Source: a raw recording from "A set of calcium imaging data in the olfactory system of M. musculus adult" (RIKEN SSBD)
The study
Two-photon GCaMP imaging in living adult mice of sensory neurons, their axon terminals in olfactory bulb glomeruli, and mitral/tufted cells, comparing activity during nasal airflow and during odors at several dilutions.

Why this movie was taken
It is one trial of a concentration series with acetophenone and guaiacol mixtures and blanks. The mouse is tracheotomized, with artificial sniffing (one cycle per 0.6 s, inferred). Mitral/tufted cells, probably their dendrites in glomeruli (inferred), express GCaMP3. The odor is a mixture containing guaiacol, 1:900 (read from the file label; proportions unknown). Stimulus times are not recorded; onset at about 55 s is inferred from sampled trials of the series, and the end is unknown. Both panels show the same 509 x 24 µm strip, 0.66 µm per displayed pixel. Top: fluorescence (gray). Bottom: dF/F against the 48-53 s mean, blurred 4 µm; black no change, red +30%, yellow +80%, white +150% or more, blue -25%, cyan -50%. Each of 207 frames averages 3 scans, 0.106 s apart, covering 48.0-69.8 s of a 73 s recording. No motion or bleaching correction; detector offset not subtracted. No glomerulus is labelled.

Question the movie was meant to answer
Does fluorescence in this strip change around the inferred odor time, and if so where, when and in which direction?

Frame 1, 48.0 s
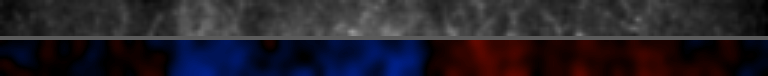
Mitral and tufted cells are the output neurons of the olfactory bulb. Each typically sends one apical dendrite into a single glomerulus, where it branches and receives glutamate from sensory axons that all carry the same odorant receptor. Periglomerular and short-axon cells add inhibition within and between glomeruli, so an odor can raise or lower output activity. GCaMP3 reports calcium entering the dendrites during spikes and synaptic drive, smoothed over several hundred milliseconds. Artificial sniffing delivers air rhythmically, and because sensory neurons can also respond to airflow itself, these cells may already be driven before any odor. The trial tests what the guaiacol-containing mixture adds to, or subtracts from, that background.

Now, about 7 s before the inferred onset, the cells are at baseline, but not uniformly quiet. Fine processes, probably dendrites, cross a diffusely fluorescent neuropil. Two neighbouring territories left of the middle, each some 50-75 µm wide and so plausibly glomerular, sit modestly below their 48-53 s mean, while a broad stretch beside them sits slightly above it. This fairly sharp split suggests that separate glomerular groups fluctuate independently, perhaps at different sniff phases. One frame cannot separate that from spontaneous activity or slight tissue movement, and low here means below average, not necessarily inhibited.

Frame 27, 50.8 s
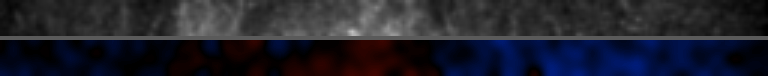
The mitral/tufted dendrites are already being driven rhythmically before odor, most likely by nasal airflow, with two groups out of step. The two territories left of the middle rise and fall once per 0.6 s sniff: they start 5-10% below their mean, crest at 48.3, 48.9, 49.4 and 50.0 s, dip in between (as at 49.8 s) and are just past another crest now. The broad stretch to their right runs nearly opposite, about 5% low now, while the far left shows little coherent change.

The patterns at 48.0 and 49.8 s nearly match, three sniffs apart, and those at 49.0 and 50.8 s match over the same interval. That supports the earlier sniff-phase idea and weakens independent spontaneous fluctuation. In other recordings, glomeruli differ in sniff-locked timing through sensory input and local inhibition; either could act here. The processes stay in place sideways, but a small rhythmic focus shift is not excluded. An odor effect must therefore outlast or exceed this cycling.

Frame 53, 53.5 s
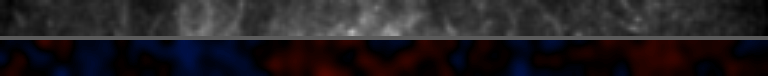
The mitral/tufted dendrites keep cycling before odor, with no sustained rise or fall. The territories from left of the middle to a border just past it sit above their mean at 51.2 s, near it at 51.7 s and clearly below at 52.1 s; over the next sniffs the middle one crests at 52.4 s, dips at 52.8 s and crests again at 53.0 s. The broad stretch beyond that border does the reverse. Frames three sniffs apart still roughly match (50.8 with 52.6 s, 51.2 with 53.1 s), so probably the airflow rhythm is simply being sampled at different phases.

The two left territories crest and dip almost together, so they share one sniff phase even though at 53.5 s the left one is slightly low and the middle one slightly high.

At 52.1 s fine processes and puncta in the right-hand stretch stand out more crisply. Calcium rising in dendrites more than in the neuropil around them would do this too, so crispness alone does not show a focus shift. The rhythm reverses within a few micrometres at one tissue border, which a glomerular boundary explains more readily than tilt, though some tissue motion may add to it.

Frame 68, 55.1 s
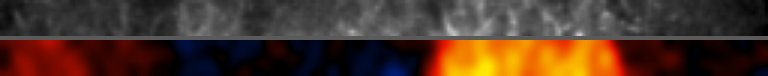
The mitral/tufted dendrites of one territory, just right of the middle, abruptly load with calcium, probably because the first odor-laden sniff has reached their receptor input. They are near baseline at 54.8 s, about 14% up at 55.0 s and about 50-70% up at 55.1 s, while earlier cycling stayed within about 8%. Processes and the neuropil between them brighten in place, within fairly sharp borders roughly 120 µm apart. Neither focus shift nor the airflow rhythm readily explains that. Glutamate from sensory axons probably drives the dendrites, with spikes adding calcium. Mouse glomeruli have a median effective diameter near 78 µm (PMC12686850), so the width fits one large glomerulus or two adjacent ones.

The broad right-hand stretch that cycled together is therefore not one functional unit: its far part barely changes. The far left rises more weakly, to about 15%, a possible second response, well beyond its almost flat baseline. The territories left of the middle stay within their cycling range, so inhibition is not shown. Timing fits the inferred onset, but persistence is still untested.

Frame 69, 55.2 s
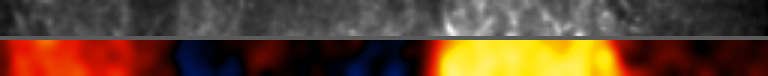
The mitral/tufted dendrites at the far left now join as a second responding group, while the territory right of the middle keeps loading with calcium. The far left climbs from about 15% to about 35%, and its neighbouring flank, barely raised at 55.1 s, reaches about 25%, making a raised zone some 80 µm wide. This area cycled little before, so the tentative second response is strengthened. The flank may be a separate glomerulus recruited slightly later, or the weaker edge of the same one; a single 0.1 s step cannot tell.

The stronger territory rises to about 90%, but its borders stay put. Calcium is therefore building within the same dendritic territory, not spreading into its neighbours. Probably its receptor input is more sensitive to the mixture, though inhibition could also set the difference. The territories between the two groups remain near baseline or modestly low, within their earlier cycling, so inhibition is still not shown.

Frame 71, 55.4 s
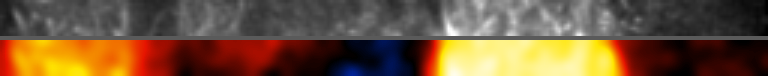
The mitral/tufted dendrites of both responding groups keep accumulating calcium, but their time courses differ. The territory right of the middle climbs to about 105% and then 113%, with a smaller gain in the last step, as if its first surge is nearing a peak. The far-left group rises steadily to about 65%. Its flank has nearly caught up at about 55% and ends at the same sharp outer border, which now favours one glomerulus filling unevenly over a separate, later one. The slower climb on the left probably reflects weaker or slower receptor input, though local inhibition could also shape it.

Between them, the territory left of the middle rises from slightly below its mean to about 10% above it, just when its next airflow crest is due, so recruitment by odor is not shown. The middle territory, which crested with it before odor, stays near baseline, with its right part 5-10% low. That missing crest could mean an early loss of drive, but one sniff cannot establish inhibition. Only about 0.3 s has passed since the first clear rise, so persistence across sniffs remains untested.

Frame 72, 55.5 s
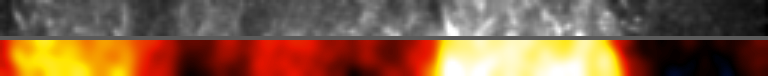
The mitral/tufted dendrites of the two odor-responding groups are still loading with calcium, but more slowly, as expected when the first surge of input approaches its peak. The territory right of the middle reaches about 125%, with parts near 145%, and the far-left group about 60-75%, both within unchanged borders.

The faster change lies between them. The middle territory goes from baseline to about 20% above its mean within 0.1 s, while its left neighbour holds near 12% and the far right stays within a few percent of baseline. The rise is about twice the middle territory's largest pre-odor crest and comes slightly after its airflow crest was due, so it may be the start of a third, later odor response. Puncta and processes there also look crisper, as dendritic calcium would make them, although a small focus shift could look similar. One frame cannot show that the rise will outlast a cycle, and the dip in part of this territory just before was too brief to count as inhibition.

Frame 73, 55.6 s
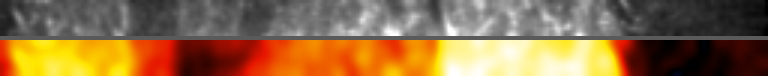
The mitral/tufted dendrites of the middle territory now join as a third, later odor-responding group. Within 0.1 s they climb from about 20% to about 50% above their mean, well beyond the earlier cycling. Neuropil and the dim gaps between processes brighten along with the puncta, so calcium entry explains this better than focus shift alone, though cycling may add to the rise.

The group lags the territory to its right by about 0.4-0.5 s, nearly one sniff. Weaker receptor input or early local inhibition could delay it, or the next sniff may have brought more odor. A dark seam still separates the two, suggesting neighbouring glomeruli with their own timing rather than calcium spreading between them.

The two earlier groups barely change, at about 70-80% and 125%, so their first surge is levelling off. The left neighbour stays near 13%, only just beyond its own cycling range, so neither recruitment nor inhibition is shown there.

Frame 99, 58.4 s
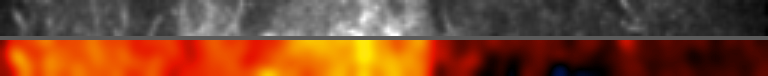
The four glomerular groups of mitral/tufted dendrites now follow different time courses, so output is being redistributed rather than simply turned off. The first and strongest group, right of the middle, falls from about 125% to roughly 55% by 56.7 s, with a smaller crest on each sniff, and is almost at baseline by 58.4 s. The middle group instead reaches nearly 100% by 56.4 s and then swings with every sniff, from troughs of about 50-60% to crests of 90-100%. The far left peaks near 90% at 55.8 s and eases to about 35-55%.

The left neighbour rises to about 55% by 55.9 s and stays above baseline, making it a fourth, weaker responder.

Three groups thus stay raised over about four sniffs, well beyond the pre-odor rhythm. The middle group's crests now fall almost half a sniff away from its pre-odor crests, so odor input, rather than the old airflow drive, probably sets its timing. Because that group is re-driven on every sniff, odor is evidently still arriving, and the fading of its neighbour across a fixed seam points to adapted receptor input or local inhibition rather than odor ending, bleaching or general focus loss. Fluorescence in the first group does not clearly fall below baseline, so suppression below the pre-odor level is not shown.

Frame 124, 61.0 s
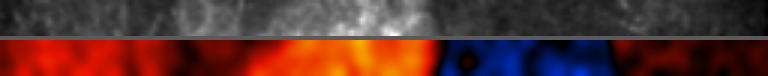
The mitral/tufted dendrites of the first and strongest responder, right of the middle, now sink below their pre-odor calcium level, turning an early excitation into apparent suppression. Small patches dip by 59.2 s; the territory as a whole crosses baseline at about 59.5 s and averages 8% low by 61.0 s, with patches 10-15% low, all within the borders of its initial surge. Its airflow rhythm shrinks to a few percent and its processes fade into the neuropil. The low level outlasts two sniffs, and the far-right neighbour still cycles slightly above baseline, so cycling, bleaching or general focus loss explain it poorly. Reduced receptor input, probably by adaptation, or local inhibition could remove the airflow drive that set the baseline. In other work, suppressed mitral/tufted calcium was nearly always accompanied by less glutamate input (PMC8059884), which favours the first.

The middle group remains excited, swinging between about 40-50% and 75-85%. Frames three sniffs apart (58.8 and 60.6 s) nearly match, so each sniff probably re-drives a sustained response. Its left neighbour follows about 0.2 s behind and reaches its own trough of about 10% at 61.0 s, so that weaker response is fading; the far left eases to about 25%.

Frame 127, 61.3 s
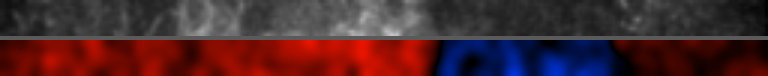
The mitral/tufted dendrites of three excited groups lose calcium together, probably because the odor has stopped arriving. The middle group's next crest, due at about 61.1-61.2 s, reaches only 47%, against 76% one sniff earlier, and the signal then falls to about 22% by 61.3 s. The far left shows no crest at all and eases from about 25% to 16%, and the left neighbour's crest reaches only 18%, against 27% before. Such a shared, near-simultaneous loss is more than an ordinary between-sniff trough, although it covers only half a sniff. The middle group falls no faster than it did between earlier sniffs, so calcium entry stopping is enough to explain it without a focus shift.

The far right still crests at about 12%, so airflow itself evidently continues.

The first responder stays about 8% low on average within the same borders, with little sign of the rhythm moving its neighbours. That modestly supports lost airflow drive, through adaptation or local inhibition, though 0.3 s is short.

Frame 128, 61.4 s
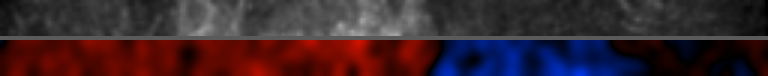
The mitral/tufted dendrites of the middle group keep losing calcium and are now only weakly above their pre-odor level. They drop from about 22% to 14%, having been near 47% only 0.3 s earlier, and their bright processes dim in place. The odor response is probably ending: this is already the lowest level since the group was recruited, and whether it refills with the next sniff will tell.

The signal is halving about every quarter of a second, the same proportional rate at which it fell between earlier sniffs. Indicators of this family decay at roughly 1-5 per second (PMC4630588), which covers this rate, so a near stop in calcium entry accounts for the fall and no focus shift is needed.

The far left and the left neighbour ease with it to about 11%, so all three excited groups are declining together. The first responder stays about 10% low within much the same borders, extending its apparent suppression.

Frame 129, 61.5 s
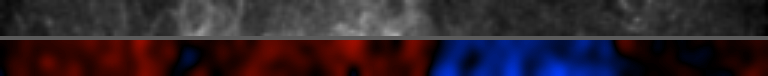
The mitral/tufted dendrites of the left neighbour now lose most of their remaining calcium signal, dropping from about 11% to 2% above their mean, with a small patch at their outer edge slightly below it. They were at about 15% at 61.3 s. Their airflow trough is due about now, roughly 0.2 s behind the middle group's, so part of this drop is probably the usual cycle, added to the decline the three excited groups share.

The middle group's decline slows in absolute terms, at about 8%, but keeps the same proportional pace, as expected of calcium decaying without new entry, and it has not refilled. The far left eases to a similar level. With three responders low together, the odor drive has probably lapsed, although its end is not recorded.

The first responder stays about 10% low, within the same borders, so its apparent suppression persists.

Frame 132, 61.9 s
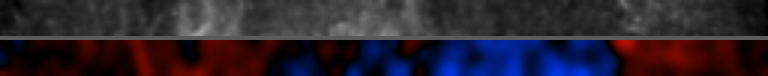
The middle group's mitral/tufted dendrites have now lost nearly all their odor-evoked calcium, probably because odor drive has ended. They fall from about 8% to a patchwork around baseline, averaging -2%, with parts 5-10% low, which is within pre-odor cycling and not suppression. The crest that should have come near 61.7 s is missing altogether, after a half-sized one at 61.0-61.1 s. At matching phases they were far higher (about 46% at 61.1 s, near baseline at 61.7 s), so a between-sniff trough or rhythmic focus shift cannot explain the loss.

The left neighbour dips to its mean at 61.7 s and rebounds to about 7% by 61.9 s, as airflow cycling would predict, while the far left fades to about 2%.

The far right crests at about 10% near 61.7 s and then eases, so airflow still arrives. The first responder, which shared that rhythm before odor, stays about 10% low across their sharp border and hardly follows it. This supports loss of its airflow drive, by adaptation or local inhibition.

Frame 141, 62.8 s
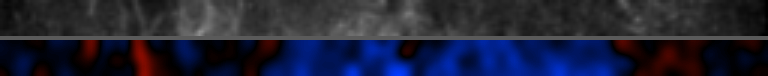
The middle group's mitral/tufted dendrites now follow the first responder below their pre-odor calcium level, so two formerly excited groups end in apparent suppression. The middle territory slides from near baseline to 5% low at 62.2 s and about 10% low by 62.7-62.8 s, with patches 15% low and no recovery over a full sniff. The first responder remains 11-13% low.

Airflow is evidently still arriving: the far right crests at about 12% at 62.4 s, one sniff after its last peak, and the left neighbour crests near 10% at 62.0 and again at 62.6 s. The two low groups hardly follow, although they cycled by about 13% before odor. Adaptation of their receptor input or lingering local inhibition could remove that drive. Processes in both groups fade into the neuropil, as expected if dendritic calcium has fallen, but slight focus drift could do the same. A thin process beside the far-left group and a spot at the middle territory's edge stay raised, through slow calcium decay or such drift.

The far left is otherwise at baseline, so its odor response has essentially ended.

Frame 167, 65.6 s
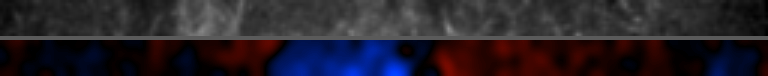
The airflow rhythm abruptly returns to the first responder's mitral/tufted dendrites, ending their apparent suppression, while the middle group stays low, so each group recovers on its own schedule. The territory right of the middle is still about 11% low and almost flat at 63.2 s. On the next sniff it crests near baseline at 63.6 s, dips again to 7% low, and then swings by about 14% each sniff, slightly more than before odor. Its successive crests climb to about 9%, 13% and 18% by 65.4 s, and its troughs from 7% low to 6% high by 65.6 s. At matching sniff phases (62.8 and 64.6 s) it changes sign, so cycling alone cannot explain this, and its fine processes re-emerge within the old borders.

Receptor input has probably recovered from adaptation, or local inhibition has lifted; the slight excess may be rebound. The roughly 4 s low period was therefore reversible, which argues against bleaching.

Across the seam, the middle group remains 10-12% low with almost no rhythm, making a general focus change unlikely; its dip began about 2.5 s later than the first group's. The left neighbour only cycles, between about +10% and -9%. The thin process beside the far-left group fades toward baseline, through calcium decay or reversed drift.

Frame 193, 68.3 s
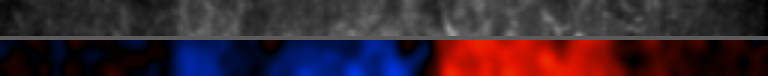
The first responder's mitral/tufted dendrites not only keep their recovered airflow rhythm but overshoot, holding calcium above the pre-odor level. Their troughs climb from about 4% at 65.7 s to 14% at 67.4 s, and their crests reach about 27% at 66.5 s and stay near 25% on each later sniff, with 26% at 68.3 s. The far right rises and dips weakly in step, and the left neighbour runs opposite (about 10% low at the crests), much as before odor.

The recovered group thus seems coupled to airflow again, with a sustained excess on top, since even its troughs no longer reach baseline. Rebound excitation, or release from local inhibition, could explain this. Processes look crisper at the crests, as dendritic calcium would make them; a focus shift may add to the cycle, but the excess stops at the old borders.

The middle group stays about 10% low, now for some 6 s, but a small rhythm is re-emerging in it, from almost none to about 5% per sniff, with crests 5% low at 68.0 s. That suggests its airflow drive is beginning to return. The far left shows no renewed response.

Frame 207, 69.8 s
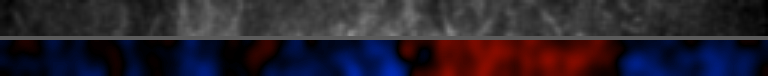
The first responder's mitral/tufted dendrites keep their overshoot, but it is shrinking, as expected if rebound drive or release from inhibition is wearing off. Its crests fall from about 26% at 68.3 s to 22% at 69.0 s and 19% at 69.6 s, with troughs of 11-15%, ending at about 12%. They never return to baseline, and the old borders hold.

The far right dips in step, to about 5% low at 69.3 and 69.8 s, while the left neighbour is lowest, 10-12% low, at 68.3, 68.9 and 69.5 s. That fits continued airflow cycling, so part of the final drop is sniff phase.

The middle group is still below its pre-odor level, but it now swings between about 11% and 5% low with each sniff, in step with the left neighbour, as before odor. Its airflow drive is therefore partly back, at roughly half the pre-odor size, which fixed drift alone would not produce.

The far left stays near or slightly below baseline. The trial thus ends with odor excitation over, one group above its starting level and its neighbour incompletely recovered.

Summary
Mitral and tufted cells carry the bulb's output. Their dendrites gather sensory-axon input glomerulus by glomerulus, under local inhibition. Before odor (48-54.8 s), neighbouring groups cycled by about 13% once per 0.6 s sniff, in opposite phase across one sharp border, probably driven by nasal airflow.

At 55.0-55.1 s the group right of the middle loaded abruptly with calcium, reaching about 125% by 55.5 s. The far left followed, reaching about 90% at 55.8 s. The middle group joined at 55.5-55.6 s and then swung with each sniff, with crests near 100% by 56.4 s. Its left neighbour reached about 55% at 55.9 s.

The first responder faded by 58.4 s, despite continued sniff-driven excitation next door, and sank to about 10% low with almost no airflow rhythm. From about 61.1 to 61.9 s the other three groups lost their excitation together, with a half-time near 0.25 s, most simply because odor ended. The first responder's rhythm returned at 63.4-63.6 s and then overshot to about 25%. The middle group slid to 10% low and flat by 62.8 s, and regained about half its rhythm by the end. Adaptation, local inhibition and rebound could together produce these sequences; calcium alone cannot separate them.

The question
Yes: fluorescence changes near the inferred odor time, in both directions. The onset is clear. Between 54.8 and 55.2 s two groups rise within fixed borders, far beyond earlier cycling, and two more follow by 56.0 s. The far right barely responds.

Decreases come later and are smaller: right of the middle from about 59.5 s, and in the middle from about 62.2 s. The first reverses fully and the second partly, so bleaching or fixed drift explains them poorly.

The series' blank trial keeps the same rhythm throughout and shows no comparable response. It does show a far-left rise of about 20% from 55.8 s and a single-sniff bump of about 15% on the right at 55.3 s, so a small part of the far-left signal may be air or residual odor. The guaiacol 1:100 trial repeats the four responses, the order of the three strongest, the shared fall near 61.6 s and the first responder's suppression. Odor is therefore the likely cause, though stimulus times are inferred and each condition was compared in one trial.

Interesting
1. The suppressed groups lose the airflow rhythm that still moves their neighbours, and the first regains it within one sniff. "Suppression" may therefore be lost excitation; elsewhere, suppressed mitral/tufted calcium usually came with reduced glutamate input (PMC8059884). Moderate confidence. Test: repeat the odor with steady airflow or none, imaging sensory terminals in the same glomeruli.

2. The first responder recovers and overshoots about 2 s after the middle group collapses, as reciprocal inhibition might predict. In the guaiacol 1:100 trial, however, the middle group also loses its excitation and the first stays low to the end, so adaptation that lasts longer at higher dose fits better. The overshoot was absent from the other odor trials examined (guaiacol 1:100, acetophenone 1:100 and 1:8100), so rebound is unconfirmed. Test: repeat 1:900 several times, or silence one glomerulus's input.

3. The middle group starts about 0.4-0.5 s after the first, nearly one sniff, and its crests shift almost half a sniff from their pre-odor phase. It may need odor to build up, or escape early inhibition. The delay is clear here, but its link to sniffing is uncertain. Test: vary concentration and the sniff phase of odor onset, with recorded valve times and a structural marker to exclude motion.

